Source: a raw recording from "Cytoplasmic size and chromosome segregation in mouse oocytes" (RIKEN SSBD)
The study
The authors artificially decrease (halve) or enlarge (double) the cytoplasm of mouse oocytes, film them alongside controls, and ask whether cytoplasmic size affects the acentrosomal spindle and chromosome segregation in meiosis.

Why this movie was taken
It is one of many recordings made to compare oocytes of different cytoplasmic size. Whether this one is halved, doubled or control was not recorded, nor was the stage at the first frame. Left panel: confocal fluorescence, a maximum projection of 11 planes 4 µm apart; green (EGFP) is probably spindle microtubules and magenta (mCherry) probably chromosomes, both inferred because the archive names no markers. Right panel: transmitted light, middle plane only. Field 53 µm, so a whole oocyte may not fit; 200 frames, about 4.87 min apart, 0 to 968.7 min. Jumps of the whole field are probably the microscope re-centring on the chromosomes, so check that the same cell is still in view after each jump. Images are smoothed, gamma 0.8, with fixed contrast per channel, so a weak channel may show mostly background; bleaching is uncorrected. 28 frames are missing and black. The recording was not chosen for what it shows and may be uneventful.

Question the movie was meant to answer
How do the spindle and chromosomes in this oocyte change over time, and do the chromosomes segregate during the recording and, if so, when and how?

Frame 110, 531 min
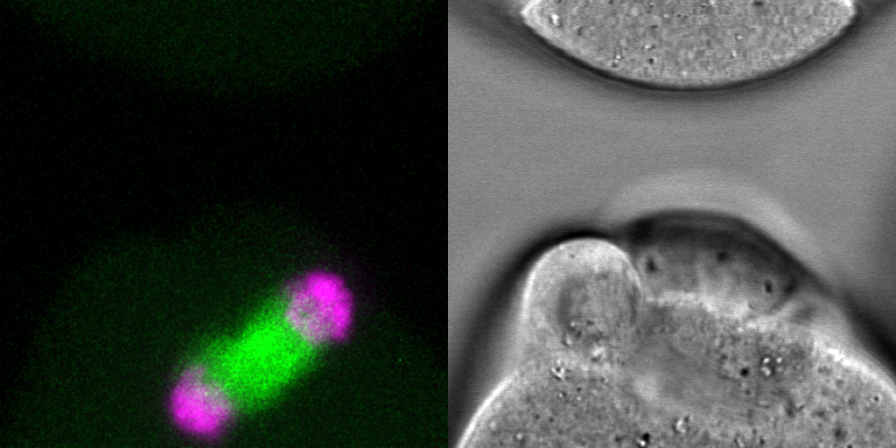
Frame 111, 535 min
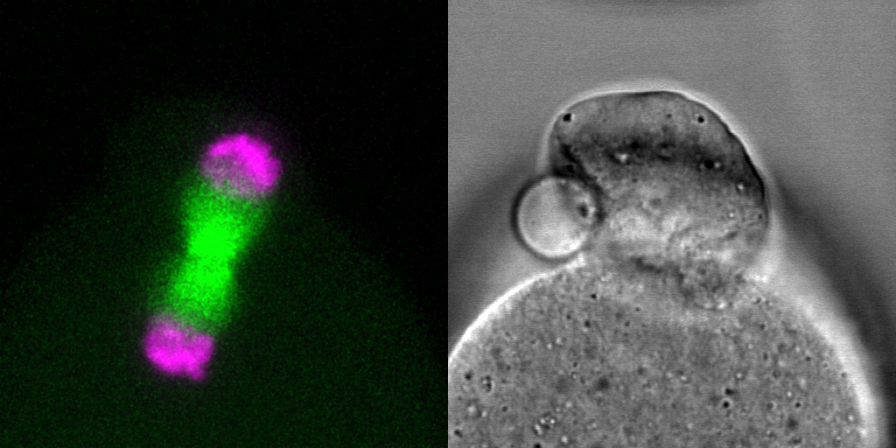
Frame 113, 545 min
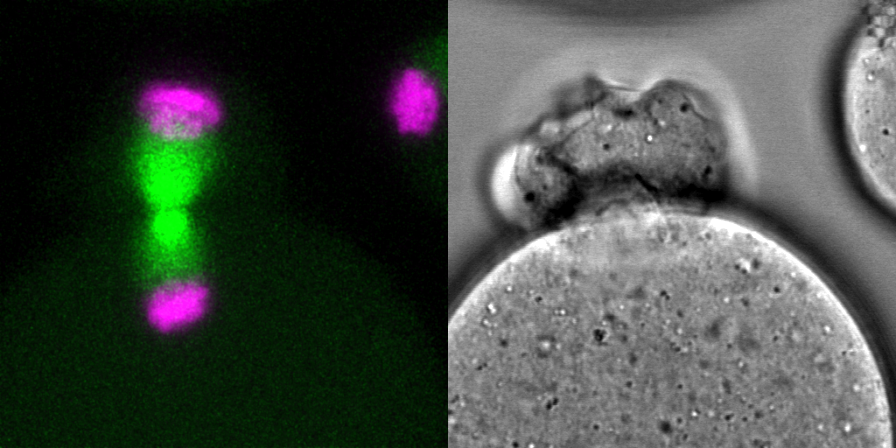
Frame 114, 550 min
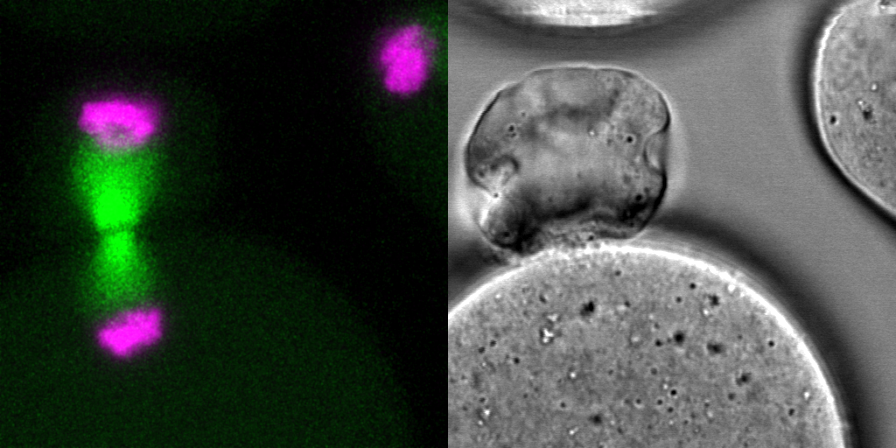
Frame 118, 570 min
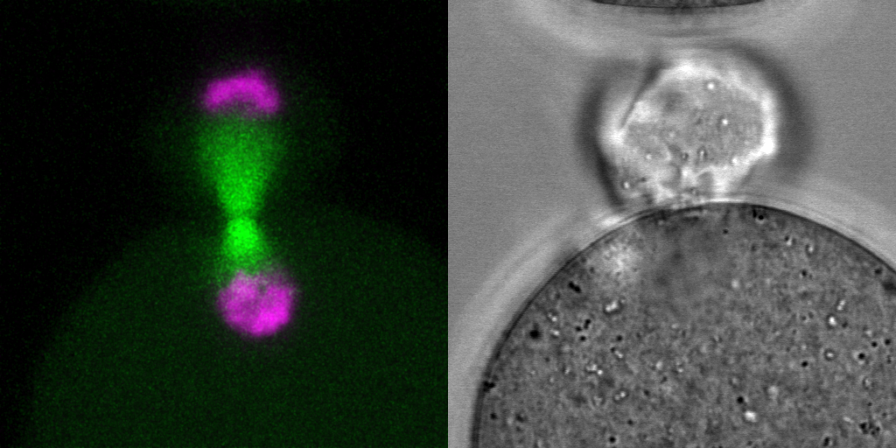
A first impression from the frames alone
Two cortical bulges form over a cortex-parallel anaphase I spindle, and symmetry breaks only after the homologues separate. Seen: the spindle lies oblique to nearly parallel to the cortex when homologues separate (511-516 min). The cortex bulges in two places (521-531 min). The spindle then swings perpendicular, and only the larger bulge receives chromosomes. Known: in mouse meiosis II, a parallel anaphase spindle can trigger a cortical response over each chromosome set before one set wins and the spindle rotates. Inference: meiosis I in this cell uses a similar late symmetry-breaking route, which may help explain the large polar body. The second bulge may instead be an unrelated bleb.

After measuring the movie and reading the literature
Two bulges form before the first polar body
In one mouse egg, and probably a second of the three seen dividing, the division machinery lay almost flat under the cell surface and two bulges rose over it; it turned upright, one bulge took chromosomes, and a small chromosome-free blob was left beside it.

The decisive test, the 3D distance of each chromosome set to the cortex, cannot be run on these projections, and no actin, myosin or Ran/Cdc42 marker was filmed. The cause of what follows is therefore untested.

At anaphase I the spindle of this oocyte lies almost flat beneath the surface. In projection its axis is 10-24 degrees from the local cortex in frames 102-106. The separated homologue sets lie at 11, -4 and 19 degrees in frames 107-109, then at 48, 74 and 77 degrees in frames 110-112.

The cortex bulges before that swing. The outline is smooth to about 1 um before anaphase, has one 2.6 um swelling at frame 107, and two peaks of 6.4 and 6.3 um at frame 108. Single-plane transmitted light shows the same two bulges, so projection did not create them. One takes a chromosome set and becomes the polar body. The other stays a small chromosome-free sphere, and a similar body is still beside the polar body late in the movie.

Three cells were seen dividing. Two bulges are measurable in one and visible in two. In L43 the spindle is near-parallel at frame 126 and two bulges appear at 127 in out-of-focus transmitted light, but the projected outline shows a single peak and the axis has already reached 50 degrees. L30, near-perpendicular, gives one bulge. L31 showed no anaphase in the frames sampled. Two shallow cells against one steep cell cannot show that angle is the cause.

Several measurements oppose a late, meiosis-II-like choice. In both shallow cells the set later expelled is already about 2 um shallower at the first anaphase frame, although the order is reversed at frame 108 of the main movie. Both bulges at frame 108 lie between the sets. A tilt of up to about 40 degrees is possible before frame 111. The empty bulge persists, whereas in meiosis II the losing protrusion collapses (PMC8448345). Polar body volume is about 5-6% of the oocyte in all three cells, by rough diameters, so the bulges do not explain its size. An ordinary bleb at the polar-body margin remains a live alternative.

The nearest paper opened, PMC6168559, describes non-perpendicular meiosis I spindles that anchor one pole and then protrude, and cites an earlier report of parallel spindles rotating after anaphase. What remains new is the second bulge and its leftover. The source paper was not available; its abstract does not mention this.

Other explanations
1. The small bulge is an ordinary pressure bleb at the polar-body margin. For: clear, round, persistent, chromosome-free; the polar body blebs at frames 112-116; the cells seem zona-free (inference). Against: equal in height to the other at frame 108, before the furrow closes. About 0.35.
2. One broad protrusion split by the midzone furrow. For: single swelling at 107, then a dip; single outline peak in L43. Against: the larger peak is itself near the midzone. About 0.3; compatible with a shallow-spindle response.
3. The winning pole was already nearer the cortex. For: about 2 um shallower in 2 of 2 cells at the first anaphase frame; tilt up to about 40 deg possible. Against: order reversed at main frame 108. About 0.5.
4. Artefact. Projection cannot create the two bulges in the main cell, since the single-plane transmitted image shows them too; it can distort angle, depth and which set a bulge overlies. Below 0.02 for the bulges; open for the geometry.
5. The bulges explain the large polar body. Not supported: polar body / oocyte volume is about 5.6% here, 4.9% in L43 and 5.3% in single-bulge L30 (diameters by eye in a check, radii).

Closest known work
Nearest opened: PMC6168559 (2018). Same: live mouse meiosis I, non-perpendicular spindles at anaphase onset, early furrowing at the nearby cortex, one pole anchoring, then migration, protrusion and asymmetric division (n=13, Fig. 8f). It notes two empty protrusions in meiosis II, that it was unknown for meiosis I whether protrusion precedes spindle entry, and an earlier report of parallel metaphase I spindles rotating after anaphase (its ref. 16, not opened). Left as new: two bulges in meiosis I and an empty leftover, not described in the passages read; its movies were not seen.
PMC8448345 (2021; opened): meiosis II, parallel spindle, two protrusions over two DNA clusters, spontaneous symmetry breaking, rotation, collapse of the loser. Differs in division and in the loser's fate.
PMC3690527 (2013; opened): two Cdc42-GTP protrusions in meiosis II; a cap over segregated homologues in anaphase I.
PMC3179692 (2011; opened): cap protrusion plus unilateral furrow drives rotation in meiosis II.
PMC7341875 (2020; searched within) and PMC3256179 (2012; searched within): no two-bulge report in the passages found.

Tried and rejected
Free-radius circle fits failed at frames 109 and 110 (R 38.7 and 23.7 um) and were replaced by a fixed 30 um radius. Green-channel segmentation of polar bodies merged neighbouring cells, so diameters were read by eye. The chromosome-cluster axis before anaphase measures the plate and was not used. The outline test did not find two peaks in L43; its dependence on threshold was not tested. Duplicate and saturation artefacts were rejected. A link to polar body size was not supported. Searches found no direct report of two protrusions in meiosis I.

